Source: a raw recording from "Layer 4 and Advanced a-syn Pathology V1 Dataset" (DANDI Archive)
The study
Alpha-synuclein preformed fibrils, which seed Lewy-like aggregates, were injected into mouse primary visual cortex (V1). Neuronal calcium was then imaged in vivo, in layer 4 at 3-6 months and in another mouse line at an advanced stage of pathology.

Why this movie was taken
It is one of many recordings made to follow V1 activity after injection; it was not chosen for its content and may be uneventful. It shows live Scnn1a-Cre:GCaMP8s mouse 1085 at 3 months; the file does not say whether it received fibrils or was a control. The run is labelled DG, read as drifting gratings; stimulus times are not stored. GCaMP8s, mainly in layer 4 excitatory neurons, brightens when they fire; it does not label aggregates. Left: two-photon fluorescence, fixed contrast. Right: same field, dF/F above each pixel's 30th percentile in this clip, black 0% to white +81%; falls below baseline are not shown, fine speckle is noise and embossed edges are tissue motion. Imaged at 10 Hz, 4 raw frames averaged: 0.4 s per frame, 150 frames, 0-59.6 s, cut from the middle of a 1500-frame run. Frames are rigidly aligned and smoothed; bleaching is uncorrected. Spatial scale unknown; orientation may be rotated or mirrored.

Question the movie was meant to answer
Which cells or regions, if any, change in fluorescence during the run, when, and are any changes shared across the field?

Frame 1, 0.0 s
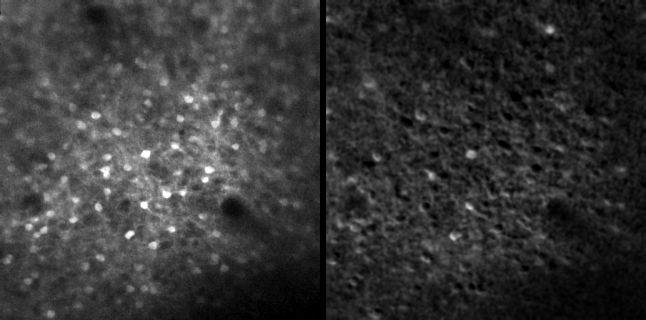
Excitatory neurons in layer 4 of mouse V1, the main cortical target of visual thalamus, are being watched through GCaMP8s. In such cells, thalamic and recurrent input drives spikes, calcium enters through voltage-gated channels, and the sensor brightens, fading within roughly a second as calcium is cleared. Gratings would normally recruit different orientation-preferring subsets in turn, while arousal and locomotion can shift the whole population. The wider study asks whether seeded alpha-synuclein disturbs this activity, but this animal's treatment is unknown and aggregates are invisible here.

The labelled somata sit scattered in a diffuse glow of dendrites and axons, densest in mid-field; the round dark gaps are probably blood vessels, which carry no sensor. Resting brightness differs widely between cells, reflecting expression, focus and baseline calcium together, so a bright soma is not necessarily a firing one.

At this moment few cell bodies stand out, but the neuropil is already about 10% above its baseline over most of the field, which may be pooled activity in many processes. One central soma is raised across its whole body, as expected for a real calcium rise, and another cell far from it, near the field's edge, is also elevated. Several other cells show only crescents paired with dark edges, more consistent with slight sideways tissue displacement than firing.

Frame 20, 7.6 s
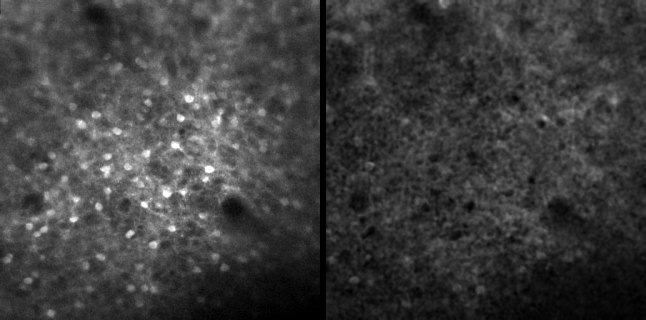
Layer 4 is now firing in brief, changing subsets, while the tangle of labelled dendrites and axons around the somata rises and falls on its own schedule. The neuropil rises further to about 16% at 0.8 s, where many soma-sized dark gaps show that cell bodies are not sharing it, and drops to about 3% by 1.2 s. By then the central soma raised at the start has faded and another dominates. At 2.4 s a dozen or more scattered somata light as whole bodies, mostly on one side of the field, against quiet neuropil. A few are still raised at 4.0 s. One cell near the field's dim side peaks at 4.8 s and is almost alone at 5.2 s, so it probably fired strongly.

The neuropil is raised again at 4.0 s, silent at 5.2 to 5.6 s and broadly raised at 7.6 s with few active somata. That last rise is not confined to tissue rich in sensor: fluorescence over the large vessel and in the dim corner climbs by a similar fraction or more, although both look spared because dim areas are damped. Scattered or out-of-focus light from active neuropil would do this, but so would a brightness change. Pooled activity in many processes, driven by gratings or arousal, is likely.

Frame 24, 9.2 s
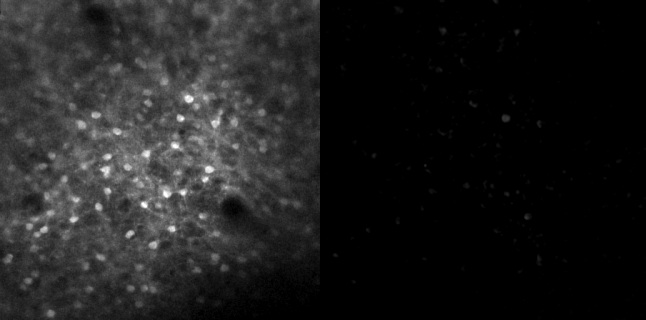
The shared activity in the layer 4 neuropil is switching off, and calcium is being cleared from its dendrites and axons. The processes stay raised through 8.0 s, dim across the field by 8.4 s and are at or below baseline almost everywhere by 9.2 s, when even the fine speckle has gone. A fall over about a second suits GCaMP8s once pooled firing stops, perhaps between gratings or as arousal drops.

The decline is not quite simultaneous: at 8.8 s the neuropil beyond the large vessel is already quiet, while mid-field and the opposite side linger. Regional differences in visual drive could cause this, but the fairly straight boundary and near-uniform final drop leave room for a brightness change.

One soma just off centre, raised with the neuropil at 7.6 s, outlasts it: its rise shrinks steadily from about 32% at 8.0 s to 11% at 9.2 s while its surroundings go dark. It therefore carries calcium of its own, probably cleared slowly or topped up by trailing spikes. Very few others do.

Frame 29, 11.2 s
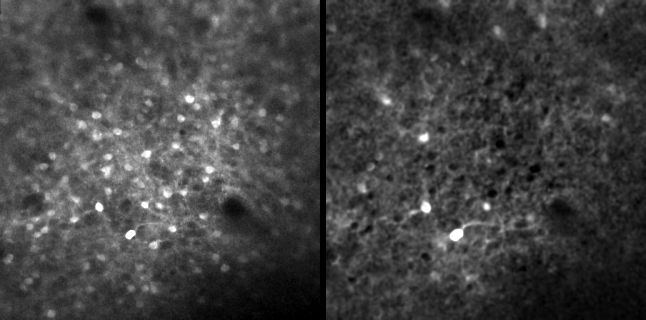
Several layer 4 neurons have begun firing hard as the shared neuropil signal returns about four seconds after its last rise. Neuropil flickers weakly at 9.6 to 10.0 s and is near baseline by 10.4 s. At 10.8 s one soma and the base of its process brighten, and by 11.2 s that cell is strongly raised with much more of the process lit. A second soma with its own process and a few others join within that 0.4 s. Calcium probably rises throughout these cells as spikes spread back into the dendrites, though the processes could be axons.

The neuropil rises across the field too. Embossed edges at 10.8 s show slight sideways displacement, but that only moves light about and would not brighten the whole field. The dark gaps that open between the active cells are mostly labelled somata that are not losing light themselves; they simply gain less than the processes around them. A focus change is therefore not needed to explain the scene, though a small one cannot be excluded. Shared synaptic drive, from a grating or arousal, could engage the neuropil and these few cells together.

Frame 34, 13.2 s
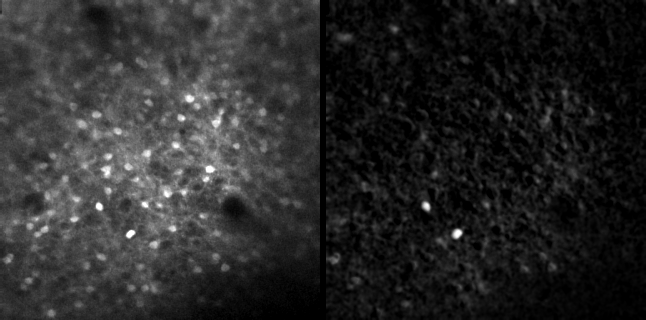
The synchronous burst is over, and the layer 4 cells that joined it are clearing calcium at different rates. The second soma and its process grow brighter by 11.6 s, when a third soma lights up beside the strongest cell. The processes then fade first, largely gone by 12.4 s, while the two main somata remain raised, though weaker, at 13.2 s; the third has faded much further. Thin processes have more membrane per volume and generally extrude calcium faster than somata. Continued firing may be sustaining the two somata.

The neuropil peaks at 11.6 s, falls sharply by 12.0 s and is near baseline at 12.4 s. These somata outlast it, which supports true firing rather than a passing brightness change. The brief field-wide rise at 12.8 s comes with the strongest embossing so far, as the brain shifts sideways, and it largely vanishes by 13.2 s. Sideways movement explains the embossed edges, but not the field as a whole growing about a tenth brighter, so some calcium signal or a small focus change must also contribute, perhaps because arousal moved the animal.

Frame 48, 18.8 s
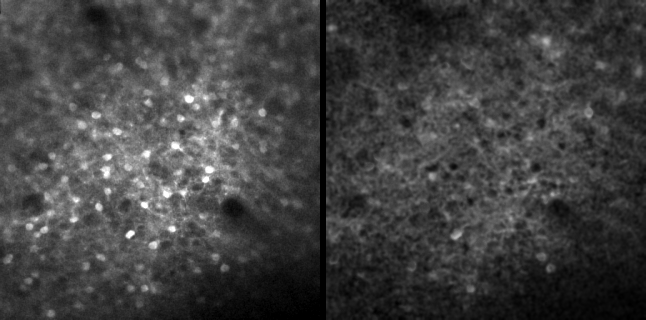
The layer 4 population falls silent, then is re-engaged twice, mostly through its neuropil rather than its cell bodies. By 14.0 s only the two persistent somata remain raised, both fading as calcium clears. At 15.6 to 16.0 s the strongest earlier cell is bright again, so it has probably fired a second burst, while its former partner recovers only weakly. The pair are thus engaged together unequally. A few others brighten with them, including another cell from the 11.2 s burst and a blurred pair probably lying out of focus, and the neuropil rises moderately. Most of this has gone by 16.8 s, and by 18.0 s the field is near baseline.

At 18.8 s the neuropil rises broadly, revealing fine processes around soma-sized dark gaps. Nearly all the gaps are labelled somata holding at or above their own resting level, so many cell bodies are not following. Synaptic input or spikes in local axons could produce this. Broad neuropil peaks near 4.0, 7.6, 11.6, 16.0 and now 18.8 s have recurred roughly every three to four seconds, which would suit repeated gratings, though without stimulus times this is a guess. In other work neuropil follows gratings more reliably than somata [PMC5519560].

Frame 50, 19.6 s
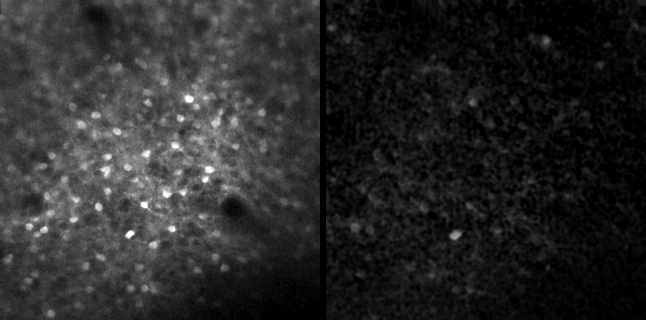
The shared rise in the layer 4 neuropil collapses within 0.8 s, leaving a few cell bodies raised. The dendrites and axons have lost about a third of their rise by 19.2 s and are near baseline by 19.6 s, a fall fast enough for GCaMP8s when pooled firing stops. The tissue beyond the large vessel empties more completely while the opposite side keeps a faint glow, much like the earlier decline near 9 s.

One soma resists the trend, and it is the same neuron that was strongest in the bursts at 11.2 and 16.0 s. Already raised at 18.8 s, it holds most of its calcium while its surroundings darken, so its whole body stands out by 19.6 s. It has probably fired a third time, again some three to four seconds after the last, as a cell tuned to a repeated stimulus might.

Some other somata gain or lose prominence. Sharp structure brightened almost as much as the diffuse glow at the peak, so a loss of focus did not create the rise. Its size still mixes out-of-plane processes with local ones and should not be read as synaptic drive alone.

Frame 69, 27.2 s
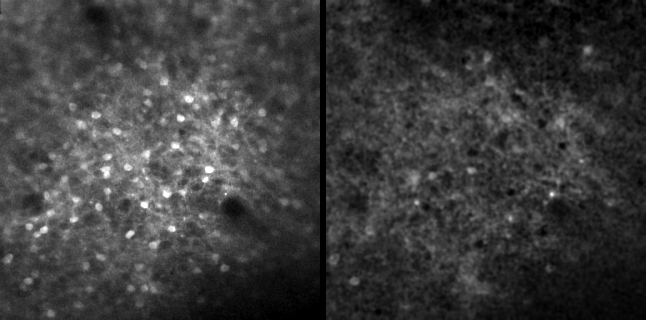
One layer 4 neuron fires strongly as the shared neuropil signal rises, then stays raised after that signal vanishes. The neuropil is raised at 20.4 s, falls quiet near 21.2 s, and rises again over 23.2 to 24.8 s. This soma begins to brighten at 24.4 s and is strong at 24.8 s, with a thin process; its dimmer centre fits a sensor largely excluded from the nucleus. At 26.0 s it is almost the only structure above baseline, so its calcium is clearly its own. The neuron active in the three earlier bursts does not simply fade: it brightens briefly again at 22.4 and 23.6 s before dropping to baseline by 26.0 s.

The near-total blackout at 26.0 s could follow a real pause in firing; the cells stay sharp and in place, so loss of focus is unlikely, though overall dimming is possible. By 27.2 s the neuropil is raised again, with soma-sized dark gaps where cell bodies follow it less, and a new bright point appears beside the large vessel, which could be a small process firing or entering focus. Broad rises near 20.4, 23.2 to 24.8 and now 27.2 s fit the roughly four-second recurrence seen earlier better than a random sequence.

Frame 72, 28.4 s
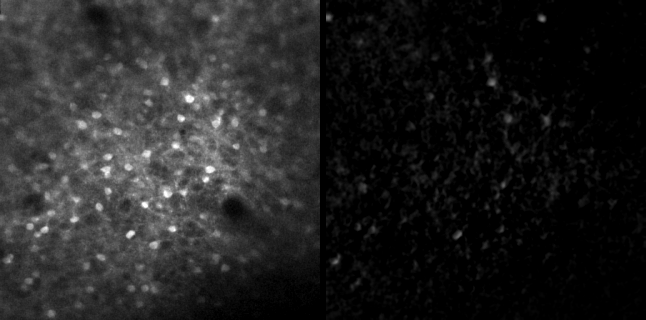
The layer 4 neuropil peaks and then falls quiet within 0.8 s, while a few somata keep their calcium for longer. The field-wide rise is strongest at 27.6 s, more than halved by 28.0 s and nearly gone at 28.4 s, as expected when pooled firing stops. At the peak the tissue is embossed, so the brain has shifted slightly, but such sideways movement cannot make the whole field brighter; the soma-sized dark gaps are mostly labelled cells whose fluorescence rises less than that of the processes around them. The bright point beside the large vessel fades over the same interval; a brief event in a small process or a slight change of focal plane would look alike.

The neuron that led the bursts at 11.2, 16.0 and 19.2 s is active again. It shows a bright crescent at 27.6 s, fills its whole body at 28.0 s and is fading at 28.4 s. Another cell, near the field's edge, becomes bright at 28.0 s and remains raised. Both outlast the neuropil, so they probably fired. The return of the same neuron near a neuropil peak, again close to four seconds after the previous rise, suggests a repeated drive.

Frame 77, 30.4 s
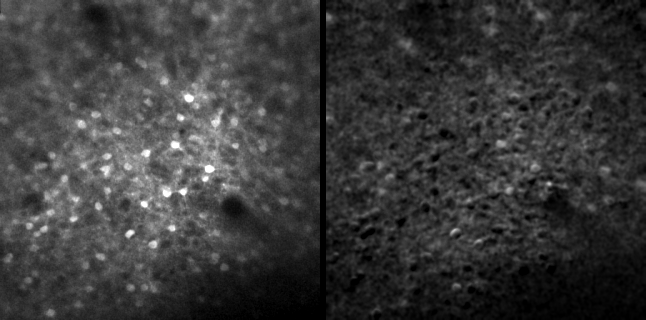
The layer 4 neuropil signal rises twice in quick succession while a small group of neurons raises its own calcium. The broad rise peaks at 29.2 s, collapses by 29.6 s and returns at 30.4 s. Both rises bring embossing, strongest in the second, so the brain is shifting sideways as the tissue brightens; the dark gaps are largely somata that follow the neuropil only weakly. Locomotion or arousal could drive movement and activity together. The first peak falls between the larger ones near 27.6 s and now, so any four-second recurrence is not strict. The bright point beside the large vessel returns at 30.4 s, while the neuron that faded after 28.0 s shows only an embossed crescent and is not clearly firing.

At 30.0 s, with neuropil nearly silent, several mid-field somata and a faint patch of tissue on the side away from the vessel stand out. Three of these somata brighten as whole bodies through the movement at 30.4 s, one from about 12% to 45% above baseline. That exceeds the general rise, so they probably fired. The field-edge soma stays raised through 30.0 s, suggesting continued firing.

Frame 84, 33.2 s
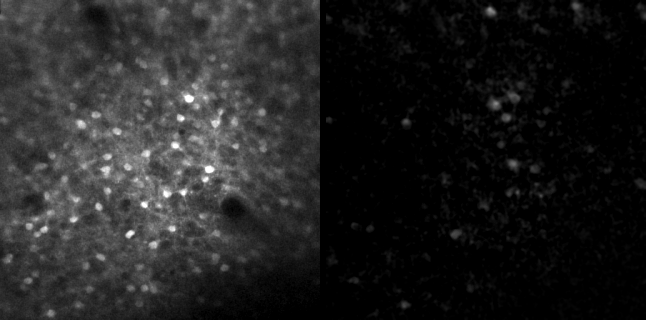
Two layer 4 neurons that fired together at 11.2 s fire together again during a shared neuropil rise, then lose their calcium at different rates as activity shifts to other somata. The neuropil stays raised to 31.2 s, even after the strong embossing goes, so movement does not explain it. The cell that was second to join the first burst brightens from a ring at 30.8 s to a strong whole-body signal at 31.2 s, then fades through 32.4 s. Its partner, only a crescent at 30.4 s, fills in by 30.8 to 31.2 s and remains bright at 32.0 s, while the field is nearly silent. Renewed firing is therefore likely in both, and the repeated pairing suggests that they share input or a stimulus preference.

The neuropil rises moderately at 32.8 s and vanishes by 33.2 s. Across this brief rise, a few mid-field somata gain calcium in sequence: two clustered cells are raised by 32.4 s, and an adjacent third by 32.8 s becomes the clearest at 33.2 s. They probably share input, but two other somata raised at 30.4 s also reappear with them, so a returning focal plane may contribute.

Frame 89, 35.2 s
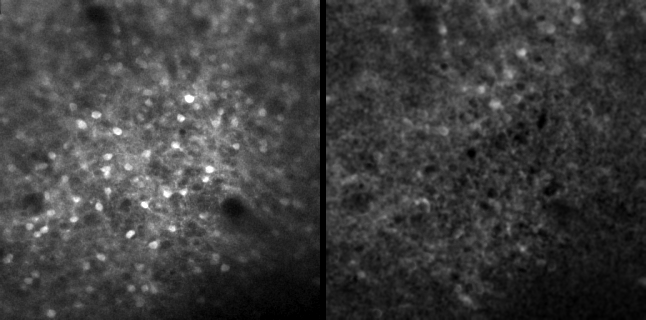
The layer 4 population falls into its deepest silence so far, then its neuropil signal returns about four seconds after the 31.2 s peak. The clustered somata fade together by 33.6 s and are almost gone by 34.0 s, probably clearing calcium without further spikes. At 34.4 s nearly the whole field is at or below baseline. The labelled somata remain sharp and in place, so a large focus change is unlikely; a true pause in firing fits, although the uniform drop could include slight overall dimming.

At 34.8 s embossing sweeps the field with only a modest rise. By 35.2 s the embossing has largely gone and the neuropil is strongly raised. That order suits locomotion or arousal, with calcium building after movement starts, but a visual stimulus could equally drive the rise. Soma-sized dark gaps mark cell bodies that gain less than the neuropil, rather than cells losing light. A few mid-field somata stand out, including the cell that was clearest at 33.2 s, so it may be firing again.

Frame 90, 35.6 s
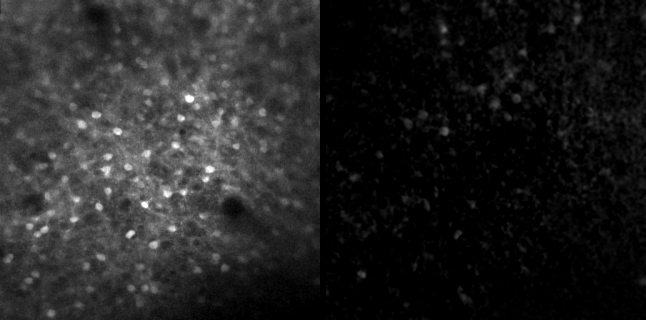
The layer 4 neuropil loses almost all of its shared signal within 0.4 s, probably because pooled firing stops and calcium is cleared. Measured against the lowest levels seen, the field loses about three-fifths of its extra fluorescence; it looks nearly total only because falls below baseline are not shown. GCaMP8s can fade that fast, with a half-decay near 0.2 s in fly visual neurons [PMC10060165], so no focus change is needed. The dark gaps vanish with the glow because gaps cannot show once the surrounding neuropil reaches baseline. The fine detail of the cells dims along with the glow, which would not happen if the tissue were returning to focus.

A few somata stay modestly above baseline. One that showed mainly a bright rim now fills its whole body, and two neighbours stand out beside it, but none is clearly brighter than before. They may hold calcium from recent spikes, or simply be recentred as their surroundings darken. The brightest soma at 35.2 s has faded sharply. A faint neuropil glow lingers mainly on the large vessel's side of the field, so the fall is not perfectly uniform.

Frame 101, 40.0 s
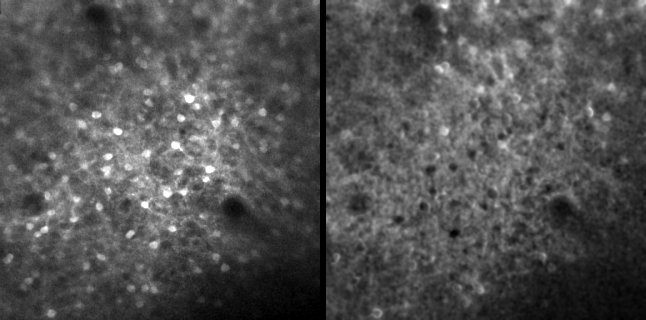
A few layer 4 neurons fire during a weak shared rise and keep their calcium as it falls away, then the population goes quiet before the neuropil returns strongly. By 36.4 s the neuropil is weakly raised and a few somata stand out, one of them the cell near the field's dim side that was active at 4.8 s. It peaks at 36.8 s, as does a mid-field soma with a short process. Both stay raised as whole bodies at 37.2 s in dark neuropil, so both probably fired. The mid-field cell is weaker and the other nearly gone by 37.6 s, and at 38.4 s almost nothing exceeds baseline, a pause nearly as deep as at 34.4 s.

By 39.2 s an uneven, embossed rise appears, and by 40.0 s it is strong almost everywhere. Sideways displacement is no greater at this peak than on average, so movement does not account for it. The darkest gap at 40.0 s is the neuron that led the early bursts: it is slightly brighter than in the pause, but gains much less than its surroundings. It is a neuron not joining this rise, rather than one pushed out of view.

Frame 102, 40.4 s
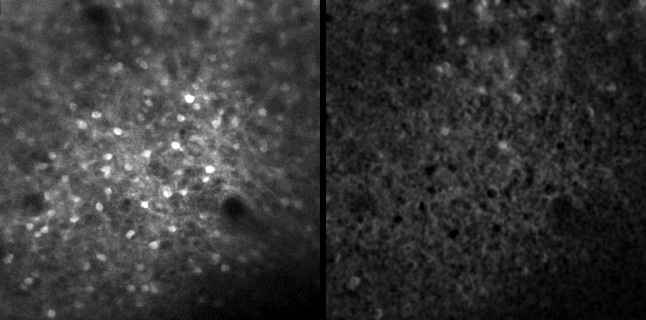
The shared signal in the layer 4 neuropil falls by more than half within 0.4 s, while a few cell bodies lose less. Most labelled cells dim together with the processes around them, as expected if pooled firing stops and calcium is cleared at a rate plausible for GCaMP8s. Many soma-sized dark gaps persist, including the deepest one. They are cells that had joined the rise only weakly, so they still sit below their surroundings until the neuropil is fully back to baseline. A focus change is not needed, and the weakening of the embossing shows only that sideways displacement has eased.

One central soma stays raised, though dimmer, and stands out from its darkened surroundings. It is the same mid-field neuron that fired with a short process at 36.8 s, so it is active again within about four seconds and probably fired with this rise. Another, mainly a crescent at 40.0 s, now fills its whole body, which recentring could explain as well as firing. The residual glow is strongest in mid-field and weakest beyond the large vessel, so the decline is uneven.

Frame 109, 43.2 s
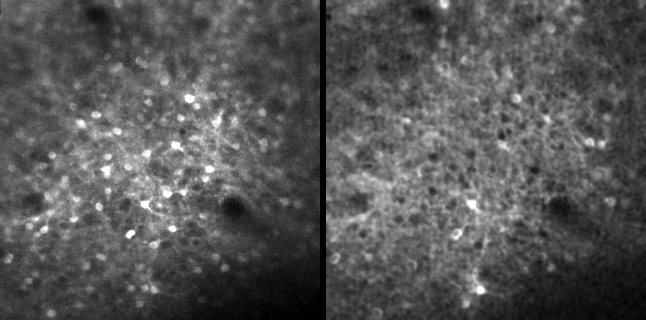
The layer 4 population drops into another deep pause, then re-engages in the largest neuropil rise so far, with a few neurons firing strongly at its height. As the neuropil dims at 40.8 s, the central soma active at 36.8 s brightens before fading by 41.6 s, so it has probably fired again. From 41.2 to 42.0 s almost nothing exceeds baseline.

The neuropil is raised by 42.4 s and climbs through 43.2 s, over at least three frames, so calcium may be building over successive bouts of firing. Soma-sized dark gaps mark cell bodies that follow only weakly; slight tissue displacement adds some embossing.

Within the last 0.4 s a mid-field soma becomes bright with a short process, and a cell near the field's edge, earlier only a blurred patch, lights up with branching processes. Spikes spreading calcium into dendrites would fit, though sharper focus may help in the second. The neuron that was the deepest gap at 40.4 s is now a bright ring, a shape that fits sensor excluded from the nucleus. It is the cell that led the early bursts, silent in the last rise and recruited into this one.

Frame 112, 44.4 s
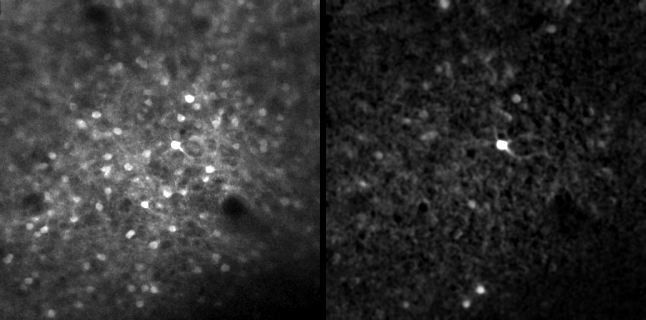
One layer 4 neuron fires strongly as the shared neuropil signal dies away. It is the mid-field cell already active at 36.8 and 40.8 s, so it has returned a third time at intervals of about four seconds, as a neuron driven by a repeated stimulus might. Only a partial rise beside dark gaps at 43.2 s, this soma fills its body by 43.6 s and is intensely bright by 44.0 s, with thin processes leaving on at least two sides. It stays bright at 44.4 s, when its surroundings are almost dark. A burst of spikes, with calcium entering its probable dendrites, explains this better than focus.

The other active cells are clearing calcium. The mid-field soma bright at 43.2 s has lost about half its rise by 44.4 s, while the field-edge cell loses its processes by 44.0 s but keeps a raised soma. Its neighbour brightens by 43.6 to 44.0 s, then weakens.

The neuropil declines stepwise over 1.2 s, and a few deep gaps outlast it where cells had followed the rise least. Pooled firing has probably tapered off rather than ended at once.

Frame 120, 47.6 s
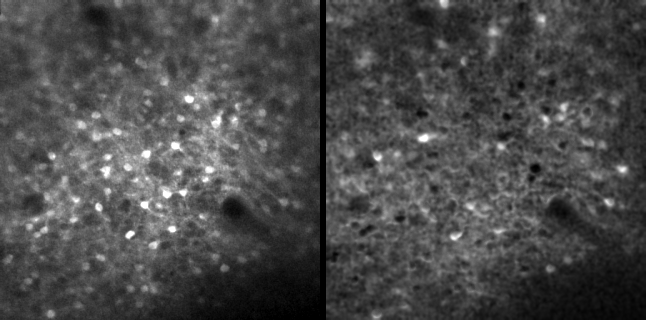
The strongly active layer 4 neuron clears its calcium as the population enters another quiet spell, then the neuropil signal returns about four seconds after its last peak. The neuron's processes are mostly gone by 44.8 s, while the soma stays intense, weakens through 45.6 and 46.0 s, and is faint at 46.4 s. This roughly two-second decline in a nearly silent field suggests a large calcium load or trailing spikes.

By 46.8 to 47.6 s the neuropil is raised almost everywhere. Embossing shows some displacement, perhaps alongside arousal or locomotion, while the soma-sized gaps are cells that brighten less than the neuropil. Many of the neurons that fired around 43 to 44 s brighten again: the intense cell, the mid-field soma with the short process, and the ring-like soma that led the early bursts, which becomes a crescent by 47.6 s. Another mid-field soma, also seen in the 11.2 and 16.0 s bursts, strengthens over these frames and gains a short process, so it probably fires. This joint return suggests a repeated drive to the same local group.

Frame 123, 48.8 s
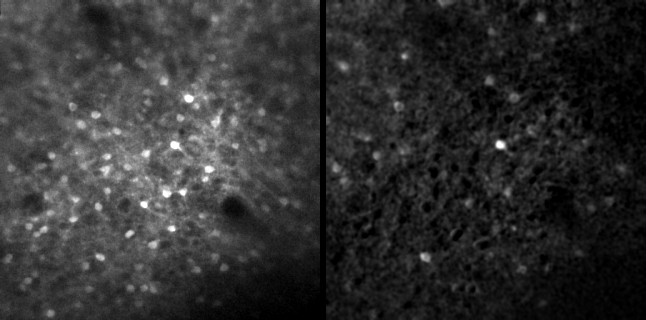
The layer 4 population is losing its shared neuropil signal again, while one neuron switches from modest to strong firing. The neuropil has fallen by a third or more by 48.0 s as pooled firing subsides. At 48.4 s it is streaked by embossing across the field, the largest sideways displacement so far, without regaining its earlier level, so brain movement can occur with little added activity. By 48.8 s it is low, emptiest beyond the large vessel. Soma-sized gaps persist, and a few labelled cells have now slipped below their own resting level, so a small focus shift is possible here.

The central soma that was intense at 44.0 s, modestly raised from 47.6 to 48.4 s, becomes the brightest cell at 48.8 s as its surroundings darken. Its whole body lights up, and it was already visible, so new spikes are likelier than refocusing. A second soma goes from crescent to filled body over the last 0.4 s, where recentring is equally plausible.

The mid-field soma that fired with its short process at 47.6 s loses about half its signal by 48.0 s and fades further by 48.8 s, at a rate calcium clearance can explain.

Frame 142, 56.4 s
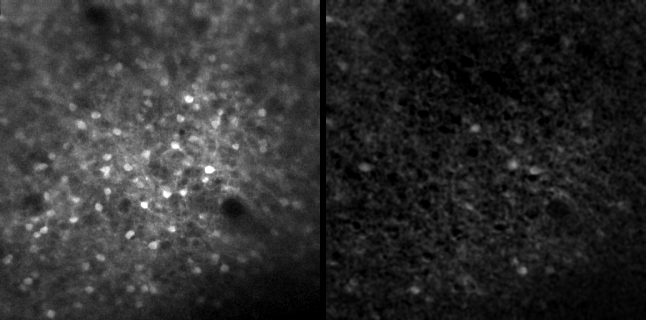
Layer 4 re-engages several of the same neurons about four seconds apart, while its shared neuropil signal rises and falls without matching them. By 50.0 s the dominant central soma is only a crescent amid embossed, modestly raised neuropil, and it then fades. At 51.2 s the neuropil is almost silent, yet a dozen or more scattered somata are raised as whole bodies, so probably from their own firing. They include the mid-field cell that fired near 43.2 and 47.2 s.

By 52.8 s the balance reverses: neuropil returns patchily and some labelled somata fall below their own resting level, the clearest hint of a focus shift so far. The cell near the field's dim side that fired at 4.8 and 36.8 s is strongly raised, so it has probably fired again.

After near-silence at 53.2 and 54.4 s, a mid-field cluster brightens by 54.8 to 55.2 s, including at least two somata active at 51.2 s. Their return suggests shared or repeated input, perhaps a grating both prefer, though embossing means a revisited focal plane may contribute. Most have faded by 56.0 s, and a weak neuropil rise at 56.4 s leaves a few modestly raised.

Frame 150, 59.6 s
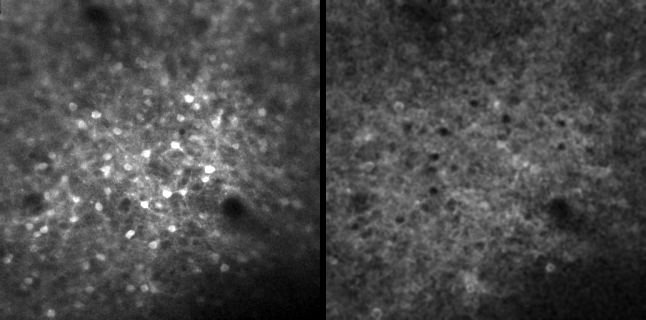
Layer 4 pauses almost completely, then its shared neuropil signal returns sharply. After brief embossing at 56.8 s, the field is nearly silent at 57.6 s except for one mid-field soma. Already raised at 56.4 s, it peaks at 57.2 s, stays visible as a whole body at 57.6 s and is only weakly raised by 58.4 s. Continued spikes, then slow clearance of calcium, would explain how it outlasts its surroundings. At 58.4 s two nearby somata are modestly raised, one of them the neuron that was intense at 44.0 s, so the same local group is probably being re-engaged weakly.

The neuropil is still faint at 59.2 s but raised almost everywhere at 59.6 s, with fluorescence over the vessel and dim corner climbing in step. The sharp gaps are labelled somata that gain less than the processes around them, while others appear as bright rings. Across the clip, shared rises recur about every four seconds and do not track sideways displacement, and the clearest single-cell firing stands out in the pauses that follow. Repeated gratings are the likeliest drive, with arousal or slow brightness changes not excluded. Nothing here isolates an alpha-synuclein effect.

